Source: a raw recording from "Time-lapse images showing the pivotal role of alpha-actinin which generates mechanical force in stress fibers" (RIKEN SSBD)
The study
The authors express in mouse C2C12 myoblasts either an shRNA against all four isoforms of the actin crosslinker alpha-actinin (a knockdown, not a knockout) or a non-targeting shRNA. The dataset has confocal time-lapse of stress fibers, FRAP of GFP-actin, and phase-contrast migration movies on glass or 2.3 kPa polyacrylamide gel.

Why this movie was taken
It is one of several control recordings in a single-cell migration assay, for comparison with knockdown cells and between substrates. Live cells expressing the non-targeting shRNA were seeded sparsely on fibronectin-coated glass and grown overnight. Grey is phase contrast (Nikon BioStation IM, 37 C, 5% CO2); there is no fluorescence. One panel, 25 frames, 10 min apart, 0 to 240 min; 0.441 µm per pixel, field 353 x 265 µm; no printed clock or scale bar. No stimulus or drug is recorded. Seven focal planes 2 µm apart were taken; the sharpest plane overall is shown throughout, so parts may be out of focus. Contrast is fixed and bright halos can clip; there is no drift or background correction. Whole-field brightness changes are probably instrumental, and stationary blurred rings or shading probably out-of-focus material or optics (both inferred). The recording was not chosen for its content and may be uneventful.

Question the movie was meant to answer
How do individual control cells on glass move and change shape, if at all, over four hours?

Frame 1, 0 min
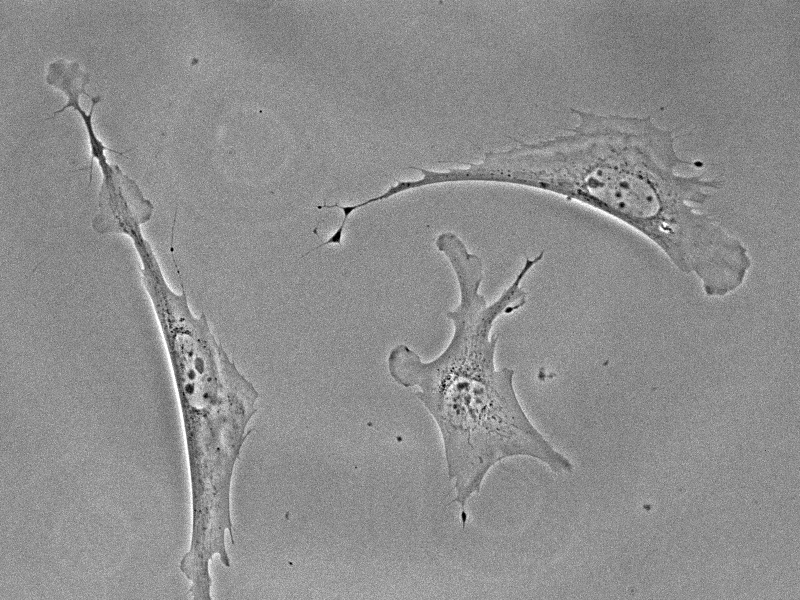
These C2C12 myoblasts are undifferentiated, single-nucleus muscle precursors that crawl by coupling actin assembly to adhesion and contraction. In such cells, polymerising actin pushes out thin lamellipodia, integrins grip the fibronectin, and myosin II pulls on stress fibers whose filaments alpha-actinin crosslinks, so that the body advances and the rear lets go. These controls carry a non-targeting shRNA and should keep their alpha-actinin; the recording asks how such cells move and reshape on rigid glass, as the baseline for the knockdown.

Three well-separated cells are spread and interphase, each with a clear nucleus containing dark nucleoli and with granules, probably vesicles or lipid droplets, clustered around it. The upper cell looks polarised, with a fan-shaped lamella beyond the nucleus and a long process opposite, thinning to branched, knobbed tips that resemble a tail still stuck down. The central cell is multipolar, with rounded lobes and narrow arms pointing several ways, so no single front dominates yet. The elongated cell has small lamellae along its long process and extends out of view at its other end. The smooth concave edges between anchored points suggest cortical tension, though phase contrast does not resolve the stress fibers. Direction of travel is still a guess from shape.

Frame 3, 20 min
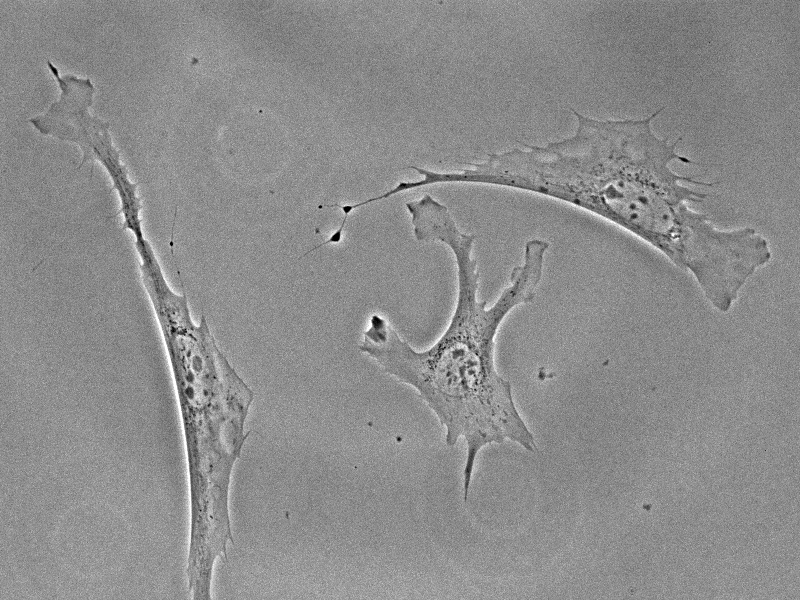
The central cell is breaking its symmetry. Its two arms nearest the upper cell and its side lobe push out, while the opposite corner retracts by roughly 15-20 µm. The rear narrows to a spike whose tip slides forward about 10 µm, so its adhesions are probably already yielding. The nucleus moves about 14 µm toward the arms, as expected if myosin II contraction is pulling the body forward against front adhesions. The side lobe ends in a dark, thick edge, probably a ruffle folding up where protrusion outran adhesion.

The upper cell's fan advances and its nucleus follows by about 10 µm while the tail tips stay put, supporting the polarity guessed from its shape.

In the elongated cell, the far tip collapses to a thin spike by 10 min as the lamella behind it shifts outward, and by 20 min a broad fan sits close behind the tip. Followed as one structure, the lamella moves at 2-3 µm/min. In neurons, growth-cone-like actin waves travel along processes at about 2-3 µm/min [PMC5741660], so this may be such a wave, though local collapse and regrowth could look the same. Its nucleus barely moves, so this protrusion has not yet become migration.

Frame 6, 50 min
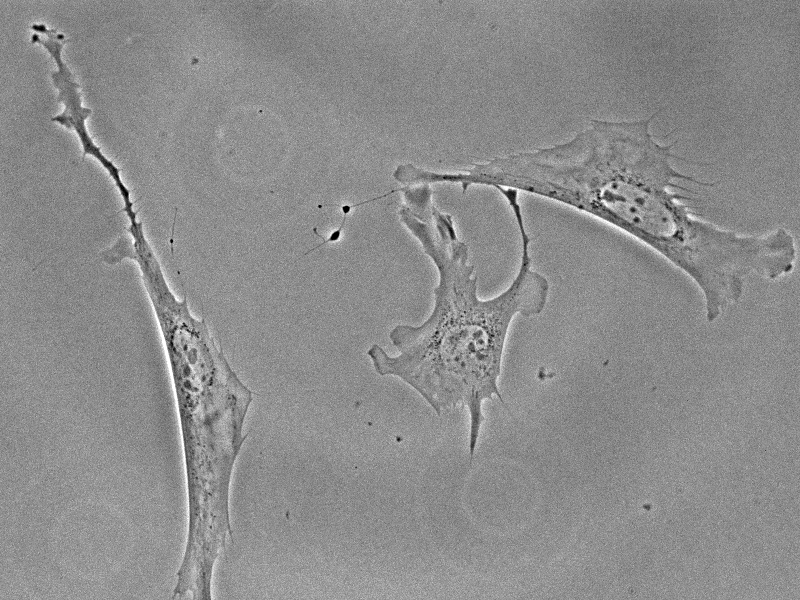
The central cell is now translocating, with its rear following. Its nucleus advances another 10 µm, and the tail spike shortens steadily by a further 15-20 µm, so its adhesions are probably sliding or releasing under myosin II tension.

Its front keeps being rebuilt. One arm reaches the upper cell's tail by 30 min on a thin, dark-ended stalk, is a broad fan short of the tail at 40 min, then meets it again with folded ruffles. The other fans out, touches the upper cell at 40 min and thins to a taut-looking strand by 50 min, while a new lamella opens at its base. This could be contact inhibition of locomotion, but the elongated cell's fan also collapses without contact.

The upper cell pushes its front out about 10 µm, and its tail draws off the knobbed tips: by 40 min the process ends bluntly about 30 µm short of the nearest knob, joined to it only by a fine strand, probably a retraction fiber. A small fan buds from the new end at 50 min. The nucleus still stalls, so neither change has yet carried the body forward.

The elongated cell's tip extends, then thickens and shrinks, while a side lobe grows roughly in place, which favours local regrowth there over a travelling wave.

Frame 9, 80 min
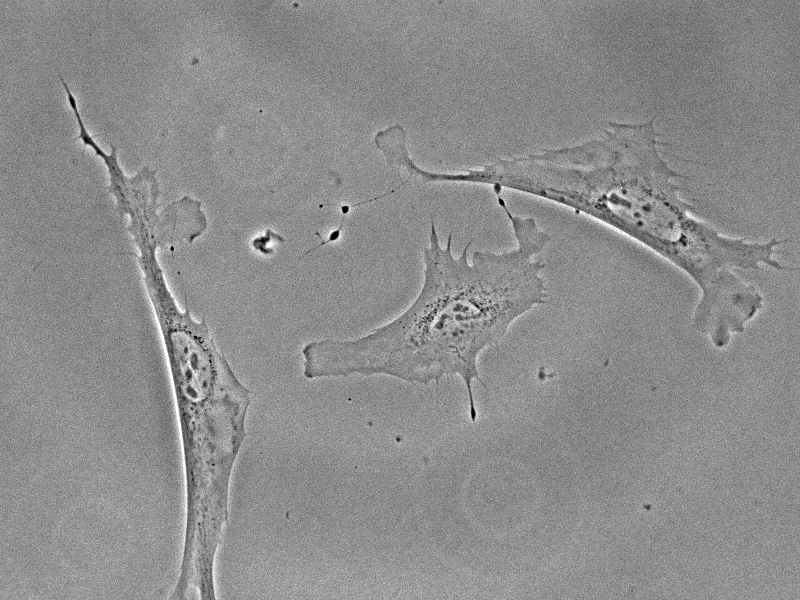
The central cell is repolarising: one contacting arm withdraws while a lobe on the other side grows. The arm that met the upper cell's tail balls up at 60 min, is a stub by 70 min and leaves only spikes, probably retraction fibers, by 80 min. Meanwhile two small side lobes fuse into one lamella that extends nearly 30 µm, probably as Rac-driven actin assembly concentrates there. This fits contact inhibition, but a second lamella still advances toward the upper cell as the adjoining strand shortens and beads, probably from lost cytoskeletal support. The rear spike shortens another 15 µm and the nucleus advances about 13 µm.

The upper cell's shortened tail now turns protrusive, its new tip growing a fan beside the strand it left. Its leading lobe narrows while a neighbouring one spreads, and with both ends active its nucleus scarcely advances.

The elongated cell's tip collapses about 20 µm by 60 min, then a lamella fans out along its shaft by 70 min and shrinks, again without net migration.

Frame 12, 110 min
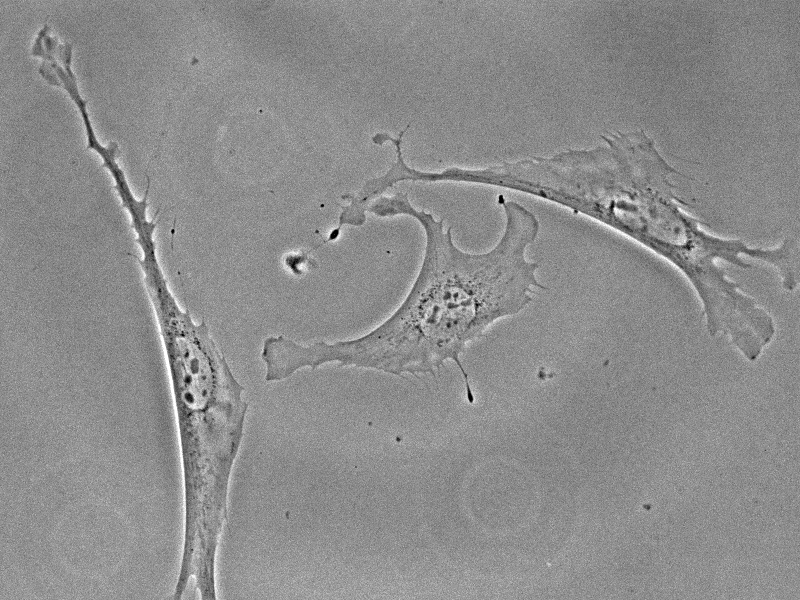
The central cell has not settled on one front. Its side lamella extends another 15-20 µm toward the elongated cell, stopping just short of contact. The arm that had withdrawn regrows from its spikes, reaches the upper cell's tail again by 100 min and curves along it. The other arm thins to a knobbed strand by 90 min and broadens again by 110 min. Contact therefore did not lastingly suppress protrusion, which weakens the contact-inhibition reading. With three arms probably pulling against one another, the nucleus moves only about 5 µm.

The upper cell's tail opens a second lamella that grows along an old beaded strand while its first fan withers. The strand, probably left by retraction, may offer a ready adhesive track. A front lobe also extends about 15 µm, so the nucleus gains little.

In the elongated cell, the shaft lamella collapses as another swells nearer the tip at 90 min, becomes a terminal fan by 100 min and carries the tip about 25 µm outward. This sequence revives the travelling-wave explanation, still without migration of the nucleus.

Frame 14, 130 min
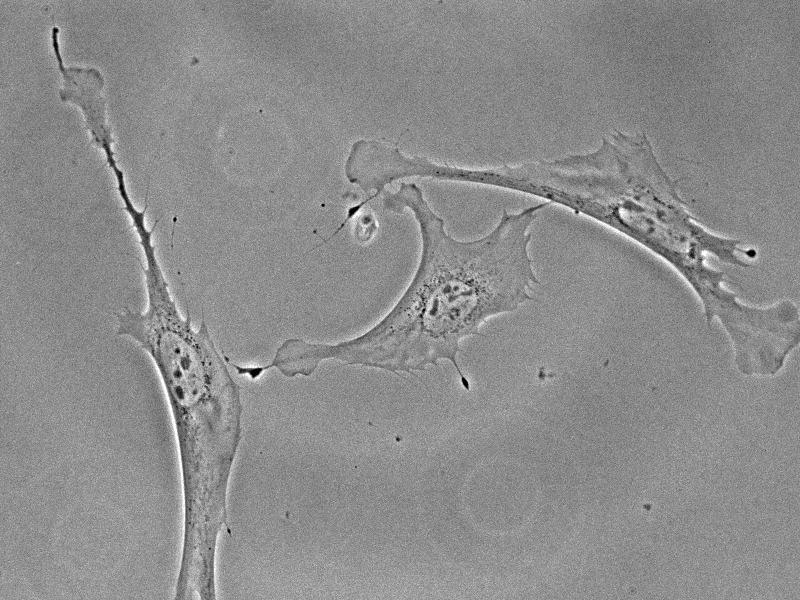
The central cell now meets the elongated cell, and collapse of its arm follows. The arm gains about 20 µm and touches near the neighbour's nucleus by 120 min, its shaft drawn thin; by 130 min its end has balled up on a thread, with a fresh lamella behind. Its arm to the upper cell likewise broadens onto that cell's shaft, then narrows to a tapered strand still reaching it. Contact may trigger withdrawal, but free tips collapse too. Its nucleus stays nearly still, consistent with balanced pulling.

In the elongated cell, the tip thins to a beaded spike while a small fan appears on the shaft and, within 10 min, sits about 25 µm farther out, favouring a travelling actin wave at roughly 2.5 µm/min. Its nucleus shifts about 6 µm by 120 min, when a side lobe opens away from the contact; the lobe has partly shrunk by 130 min.

The upper cell loses one front arm as the neighbouring lobe advances. Its tail withdraws the strand-following lamella and opens a broad fan beside it, probably reflecting competition for actin machinery or membrane. One large knob remains where the lamella had covered two, so the cell probably dragged or took back some of that membrane.

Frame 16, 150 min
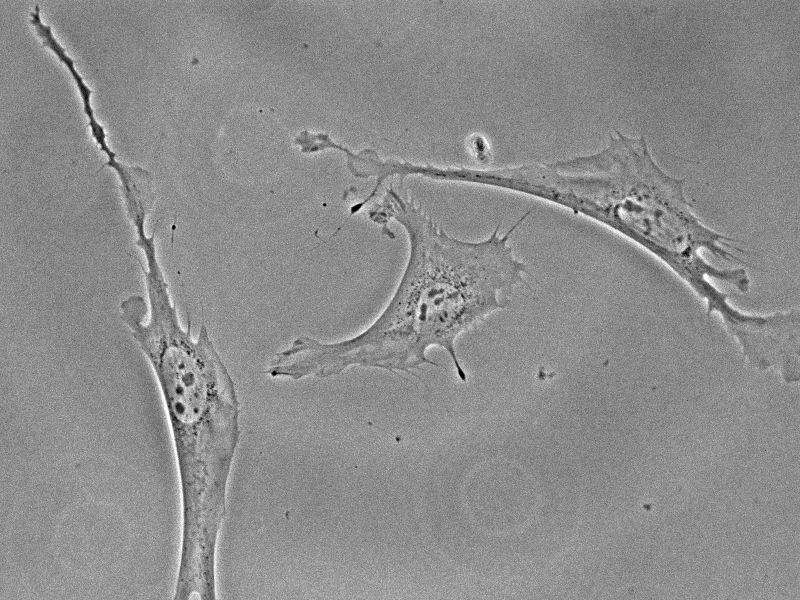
The central cell's balance is tipping toward the elongated cell. Its opposite arm lets go of the upper cell's shaft and shrinks to spikes, and the arm at the upper cell's tail crumples back, leaving a row of probable retraction fibers. The third arm also breaks contact: its tip draws back about 15 µm, briefly re-fans, then broadens into a ruffled lamella along the whole arm. The nucleus shifts about 5 µm that way, as expected if the remaining adhesions win the pull.

The elongated cell repeats its cycle. The shaft fan reaches the tip by 140 min, at about 2.5 µm/min, then collapses to a beaded spike as another fan opens far back. This repeat strengthens the travelling-wave reading. The tip gains about 12 µm, but the nucleus moves about 7 µm the other way, perhaps pulled by the unseen end.

The upper cell's tail tip advances about 22 µm, leaving a thin neck with a second fan behind, while the front spreads out of view. The nucleus stays put, so the cell stretches without migrating.

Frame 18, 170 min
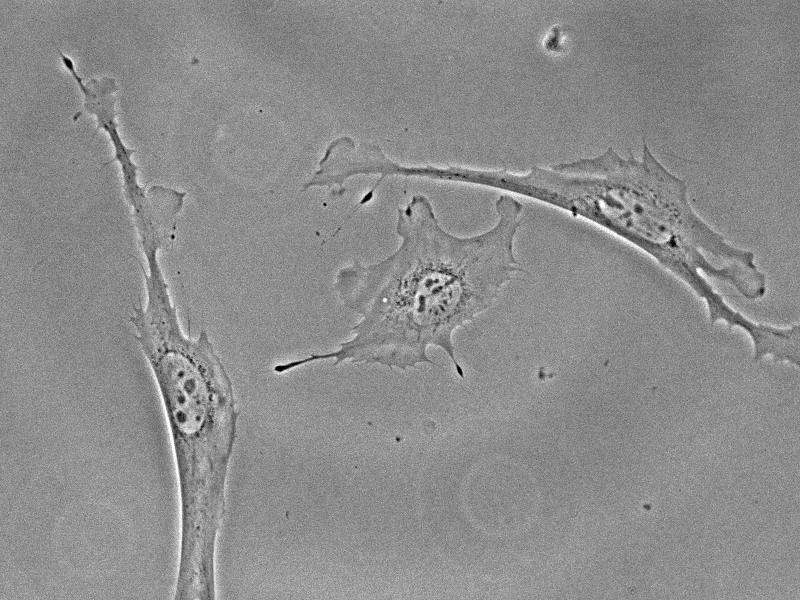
The central cell's commitment toward the elongated cell fails. That arm loses its lamella and thins to a stalk by 170 min, but its dark tip hardly moves, so distal adhesions probably hold while the cytoplasm withdraws. Protrusion returns elsewhere: both arms facing the upper cell rebuild from spikes into blunt lobes, and a new lamella fills the concave edge between arms. The nucleus moves about 4-5 µm toward the rebuilt arms, roughly at right angles to the failing one, as expected if traction has passed to them.

The elongated cell's shaft fan travels toward the tip at about 3, then 1.5 µm/min, while a second fan opens behind it. Overlapping fans further support travelling actin waves. The tip retracts over 20 µm toward the oncoming fan; in neurons an approaching wave likewise draws the tip back by 15-20 µm through myosin II before merging with it [PMC5741660], so this retraction fits the wave reading.

In the upper cell, the tail's thin neck collapses, then a broad fan replaces it. The visible leading lamella narrows as its neighbouring lobe extends, and the nucleus shifts about 9 µm tailward, probably because front traction has weakened.

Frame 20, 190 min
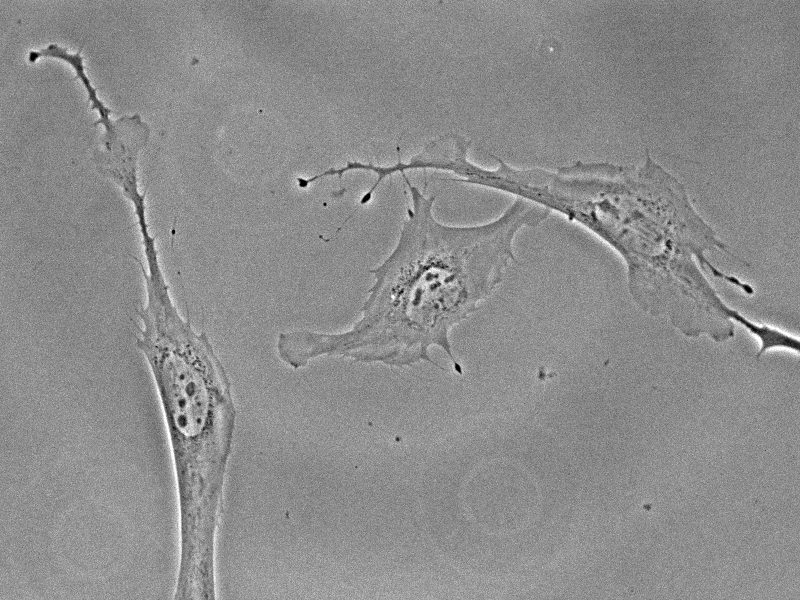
The upper cell is repolarising: a new lamella breaks out of the smooth, taut edge beside its nucleus, reaching about 20 µm out by 180 min and widening along the leading process by 190 min. The old front lobe thins to a beaded strand and the outer leading process narrows, fitting competition for actin machinery or membrane. The nucleus shifts about 5 µm, turning toward the new side, and loses contrast, probably because the body flattens as it spreads, though focus may contribute. The tail fan also collapses to a knobbed strand while another opens along its shaft.

The central cell's stalk retracts about 17 µm by 180 min, so its distal grip was temporary, then regrows a similar distance as a broad lamella. The concave-edge lamella collapses. One arm reaches the upper cell's tail at 180 min and appears to slip across it, a lobe emerging on the far side, before shrinking to spikes by 190 min; the other spreads onto that cell's shaft. Crossing a neighbour argues against prompt contact inhibition there. The nucleus stays put, consistent with balanced pulling.

In the elongated cell, the leading fan reaches the tip at about 2.3 µm/min. The second scarcely moves until 180 min, then lies about 30 µm farther out, so it either started late or formed anew. The tip gains about 7 µm by 180 min before thinning, without migration of the nucleus.

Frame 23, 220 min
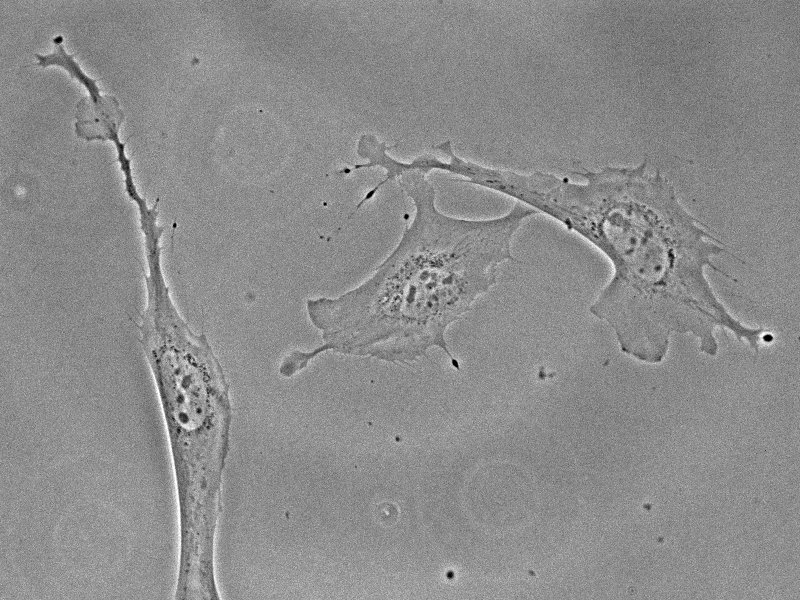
The upper cell consolidates the new front it opened beside its nucleus. Its old leading process thins and by 210 min has withdrawn into view as a rounded, phase-bright-edged knob, so most of its adhesions there have probably released. The side lamella meanwhile pushes out roughly 20 µm and the nucleus follows by about 9 µm, as expected if traction has shifted to that side. The tail tip also shortens by about 20 µm, though small fans persist on it. The nucleus regains contrast while the lamella is even larger, so focus may explain its earlier fading better than flattening.

The central cell's arm toward the elongated cell pulls back as an adjacent lamella spreads, folds into ruffles and leaves two competing lobes. Another arm rebuilds and recontacts the upper cell's tail. The third stays on the upper cell's shaft in every frame, tapering to a taut point, so this contact persists for 30 min without collapse. The nucleus shifts only about 2 µm, probably held between these attachments.

The elongated cell's fan reaches the tip by 200 min at 3-4 µm/min, splits and collapses. The next fan lies nearly 50 µm farther out after 10 min, so it either accelerated or formed separately. Its nucleus stays put.

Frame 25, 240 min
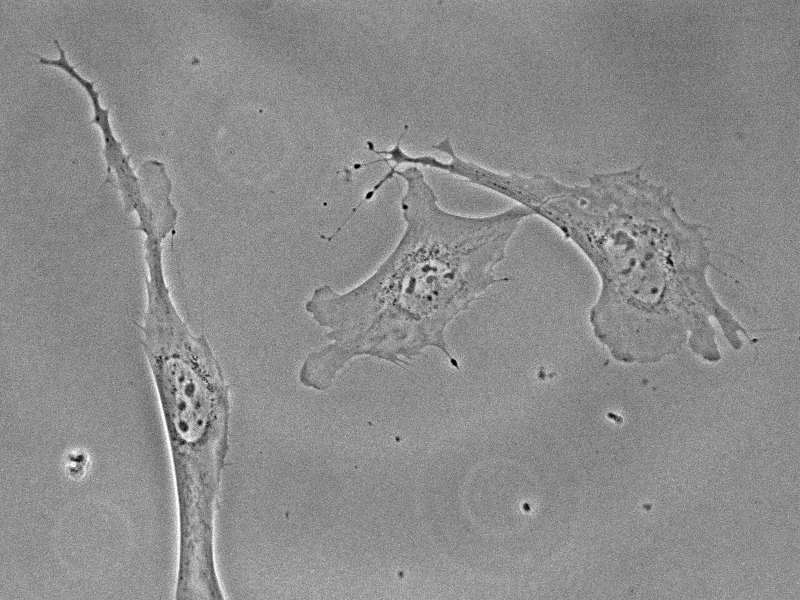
The upper cell is turning its new front into movement. Its nucleus advances about 10 µm toward the side lamella, while that lamella's far edge mostly stalls and its concave flank fills in. The old leading process shortens again, trailing a thin probable retraction fiber, and the tail fan collapses to beaded strands, so traction has probably shifted to the new side.

The central cell's two lobes facing the elongated cell alternate: one retracts about 15 µm at 230 min as the other extends and folds, then the pattern reverses. This supports competition for actin machinery or membrane; the nucleus barely moves.

In the elongated cell, fans appear progressively nearer the nucleus, about 25 µm per step, and switch sides. My outward-wave reading therefore cannot cover all its fans; separate local bursts are equally plausible here.

Over four hours, these controls reshape constantly but translocate only in episodes, when one front dominates; their contacts complicate a strictly single-cell baseline.

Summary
These myoblasts move when actin-driven protrusion and adhesion at one front outpull the others and the rear yields. Molecular roles here come from other work; the movie shows only shape.

The central cell broke symmetry by 20 min, and its nucleus moved about 35 µm by 80 min as its rear spike shortened. It then kept several competing arms, repeatedly touching its neighbours, and its nucleus moved only about 20 µm more by 240 min, probably because traction was balanced.

The upper cell's tail drew off its knobbed tips by 40 min. Its nucleus crept about 19 µm forward by 120 min, then slipped back about 9 µm by 170 min as the cell stretched between an active front and tail. At 180 min it opened a lamella beside its nucleus. Its old leading process withdrew by 210 min, and the nucleus moved about 19 µm toward the new front between 190 and 240 min.

The elongated cell repeatedly formed and lost fans along its visible process, but its nucleus ended only about 13-15 µm from its start, displaced toward its unseen end, so active protrusion alone did not move the cell that way.

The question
The movie answers partly. All three control cells reshape throughout, most lamellae forming and collapsing within 10-20 min, but they translocate unequally and in episodes. Frames at 0 and 80 min show the central cell's main advance; 130 to 240 min show its slowing with several arms. Frames at 190 and 240 min show the upper cell's repolarisation and movement. Frames at 120 and 190 min show the elongated cell's nucleus drifting away from its active process.

Three cells cannot define control behaviour, contacts compromise the single-cell comparison, and two cells partly leave view. Ten-minute sampling misses fast protrusion dynamics. Without knockdown or gel recordings, nothing here shows what alpha-actinin or stiffness contributes.

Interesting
1. Fans recur along the elongated cell's process, as on the processes of a cell in another control field. Several appear to travel outward at mostly 1.4-3.7 µm/min, and the tip draws back over 20 µm before some arrive, with no net elongation. Neuronal actin waves travel at 2-3 µm/min and also pull the tip back without net growth [PMC5741660]. From 220 to 240 min, however, fans appear nearer the nucleus. Recurrence is clear; travel is moderately supported. Imaging LifeAct every few seconds, with and without Arp2/3 or myosin II inhibition, would separate waves from local bursts.

2. The central cell's arms often withdraw after contact, yet later recontact the same neighbour. One appears to cross the upper cell's tail at 180 min, and another stays on its shaft from 190 to 240 min. Free tips also collapse, so I have low confidence in contact inhibition. Comparing collapse timing for contacting and free arms across many cells, with N- and M-cadherin both blocked because they may substitute for each other in myoblast fusion [PMC4728358], would test it.

3. The upper cell's tail leaves knobs on a fine strand by 40 min, and a later lamella extends along it (100-120 min), one of two large knobs disappearing as it withdraws. These may be retraction fibers, perhaps bearing migrasomes, which form at fiber tips and intersections [PMC5674152], and may guide regrowth. The residues are clear; their identity and guidance are speculative. TSPAN4 and integrin labelling, then laser removal of strands, would test both.

